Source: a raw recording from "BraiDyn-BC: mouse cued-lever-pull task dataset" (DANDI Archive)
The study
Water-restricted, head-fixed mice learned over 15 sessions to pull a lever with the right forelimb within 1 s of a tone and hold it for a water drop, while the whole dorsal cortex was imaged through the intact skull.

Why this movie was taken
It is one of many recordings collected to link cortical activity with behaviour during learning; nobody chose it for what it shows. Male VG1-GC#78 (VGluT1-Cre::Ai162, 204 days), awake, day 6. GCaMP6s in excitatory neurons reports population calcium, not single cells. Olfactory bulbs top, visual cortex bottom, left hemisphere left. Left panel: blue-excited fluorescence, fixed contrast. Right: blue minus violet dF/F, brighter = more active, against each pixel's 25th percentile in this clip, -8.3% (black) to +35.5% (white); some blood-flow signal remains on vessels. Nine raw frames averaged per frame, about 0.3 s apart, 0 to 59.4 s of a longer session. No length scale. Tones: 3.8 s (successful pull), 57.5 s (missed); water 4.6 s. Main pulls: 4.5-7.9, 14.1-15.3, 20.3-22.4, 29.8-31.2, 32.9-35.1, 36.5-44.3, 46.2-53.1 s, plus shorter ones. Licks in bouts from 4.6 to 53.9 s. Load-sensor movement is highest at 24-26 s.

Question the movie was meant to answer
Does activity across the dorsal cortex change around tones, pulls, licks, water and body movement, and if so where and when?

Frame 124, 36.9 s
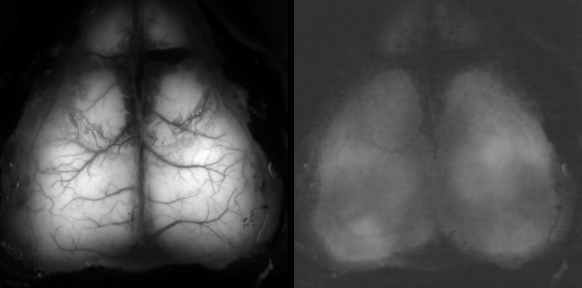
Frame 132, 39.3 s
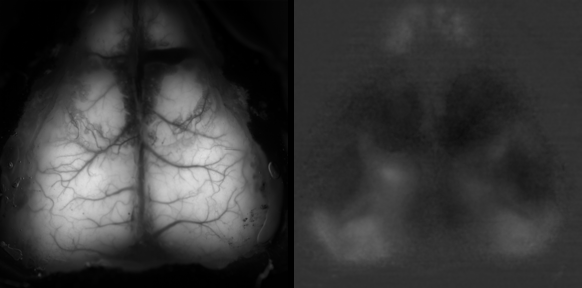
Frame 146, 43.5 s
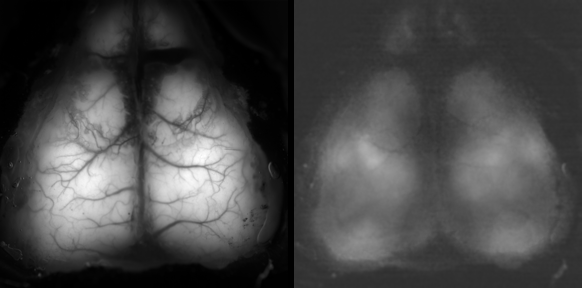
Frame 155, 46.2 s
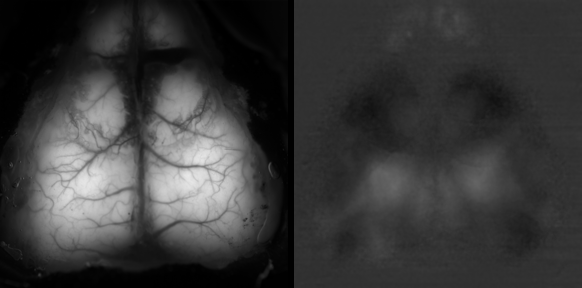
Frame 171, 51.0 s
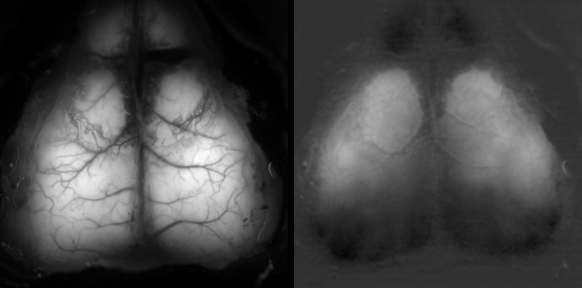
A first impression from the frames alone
Small left-sided limb foci stand out during lever holding when the broad body wave is absent. Seen: at 39.0-39.3 s a compact left focus, probably hindlimb, remains while its surround fades. At 40.5 s it is a faint island inside deep suppression, with no match on the right. At 42.3 s a left forelimb-territory spot appears, and at 49.2 s a faint left spot is again clearer than the right. All fall inside logged pulls with little body movement or licking. During vigorous body waves the right forelimb focus is usually stronger. Inference: the contralateral signal for the right pulling limb may be small, and visible only when bilateral movement-related activity is low. The notes treated the left lead mainly as an exception to a right-sided bias.

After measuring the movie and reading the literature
One-sided limb-area spots are not hold-specific
Small bright spots in the left limb areas of a mouse's cortex while it holds a lever with its right paw are real, but similar spots also appear without a pull, during vigorous movement, or on the right side, so they do not by themselves mark the working paw.

The decisive tests, tracking the paws, mapping limb areas by stimulation and repeating with the left limb, cannot be done with these movies. What follows concerns two clips of one mouse.

This mouse's cortex is mostly bilaterally active when it moves, yet small spots sometimes light on one side. The first reader saw left spots at 39-49 s during long pulls by the right paw and proposed a contralateral limb signal unmasked when movement is low.

The spots exist but differ. At 39.3 s a left hindlimb-like field has local contrast 4.1% against -0.1% at its mirror, and the difference is in blue fluorescence alone; noise is about 0.5%. It decays by about 41 s although the lever stays pulled to 44.3 s. The 42.3 s spots belong to a wider left-leaning rise before licking. The 49.2 s spot is weak, at neither limb site, and baseline-sensitive.

Under one threshold, main has 7 left and 10 right one-sided episodes and rest has 5 and 5. Only 2 of the 12 left ones lie wholly in still holds. A left forelimb spot of 3.2 against 0.0 appears at 57.6 s, still and with no pull. Left hindlimb leads fill 22 of 84 moving or licking frames, so low movement is not required. The reader was right that the right forelimb field dominates in movement (r = -0.65).

Evidence against my reading: left hindlimb leads occupy 13 of 46 still-pull but 2 of 69 still-no-pull frames, with contrast p = 0.017. Leaving out the strongest hold keeps +0.82. A small forelimb trend exists at rest (p = 0.02, or 0.11 unfiltered), and two movies from other mice show left-positive pull-onset changes. But the rest clip has no left lead in 28 still-pull frames, and main's forelimb field shows no pull effect (p = 0.64). A hindlimb association in this minute may be chance from three holds or posture.

The best account is brief activity of single limb fields on either side, from small uninstructed movements, sensory feedback or spontaneous events. That cause is untested. Frame averaging and baseline choice could not produce the 39 s or 57 s foci, though the short excerpt could produce an accidental link to holding.

The passages I read of the source paper do not compare hemispheres during holding. The nearest opened work reports largely bilateral activity with modest contralateral bias during one-paw force; others report limb cortex rising before opposite-limb movements and contralateral fields on limb displacement. This is an ordinary kind of limb-field activity.

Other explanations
1. Contralateral signal of the pulling right limb masked by bilateral activity (as proposed): about 15%. For: the hindlimb contrast above; rest forelimb +0.41, p = 0.02 in local contrast, holds +0.57, +1.16, +0.47. Against: rest forelimb p = 0.11 unfiltered and 0 of 28 frames over threshold; strongest focus at a hindlimb-like, not forelimb, site; the hindlimb lead also appears in vigorous movement; pull-onset L-R within its shuffled range in main and rest.
2. Right-paw force below the lever threshold explaining 57-59 s: about 10%. The lead starts near 56.4 s, before the missed tone; a pull is logged at 59.4 s. Untestable without paw video.
3. Slow calcium decay with unequal left/right gain: about 8% as a sole cause. It fits the fading at 39-41 s and 46.5 s, not the side reversals.
4. Processing artefact: about 2%. The foci are in blue fluorescence alone. Changing the per-pixel baseline (25th percentile, median, still-no-pull mean) leaves 39.3 s at +3.2 to +4.0 and 57.6 s forelimb at +2.6 to +3.5, but moves faint cases: 49.2 s hindlimb +0.2 to +1.0, 42.3 s forelimb +0.6 to +1.5, and 49.2 s forelimb stays negative. Nine-frame averaging (0.3 s) cannot create a side difference but blurs onset order. The 60 s excerpt limits the number of holds and could produce the apparent pull association by chance.

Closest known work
Nearest: PMC13485463 (passages opened): mouse fMRI of unilateral forepaw force; activation largely bilateral with a modest contralateral bias, not significant in the laterality ANOVA (p = 0.3). Same: weak side bias on bilateral activity. Differs: BOLD, group average, no single focal events.
PMC9671502 (passages opened): widefield, right-paw self-initiated pulls; right upper-limb cortex rises before unrewarded left-limb movements. Same: opposite-hemisphere limb cortex around one limb's movement. Differs: trial averages with tracked paws.
PMC10097678 (passages opened): passive forelimb displacement activates contralateral forelimb S1 and M1. Differs: imposed stimulus.
Not opened: PMC5328594 (abstract only). Left as new: only the single-event description in one mouse, with no established link to holding.

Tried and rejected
- Still/lick-free pull contrast with circular shifts: hindlimb positive in main, unfiltered too (+2.99, 0 of the shifts as large); not at rest. Leave-one-hold-out: hindlimb +0.82 to +1.99; so my earlier 'one hold dominates' is narrowed to 'the largest hold contributes most'.
- Pull-onset left-minus-right maps, five awake movies: main and rest inside the shuffled range, rec_16131000 just below its limit, rec_16130960 (1.85 vs 1.32) and rec_16130999 (1.71 vs 1.28) above the left-positive limit, which goes against my reading; the latter also exceeds the opposite limit, limb sites were not mapped, and onset is not still holding.
- Limits: load only in 2-s bins; frames autocorrelated; sites chosen from activity peaks; episode counts depend on the threshold; frame-level pull labels are padded by up to 0.3 s.

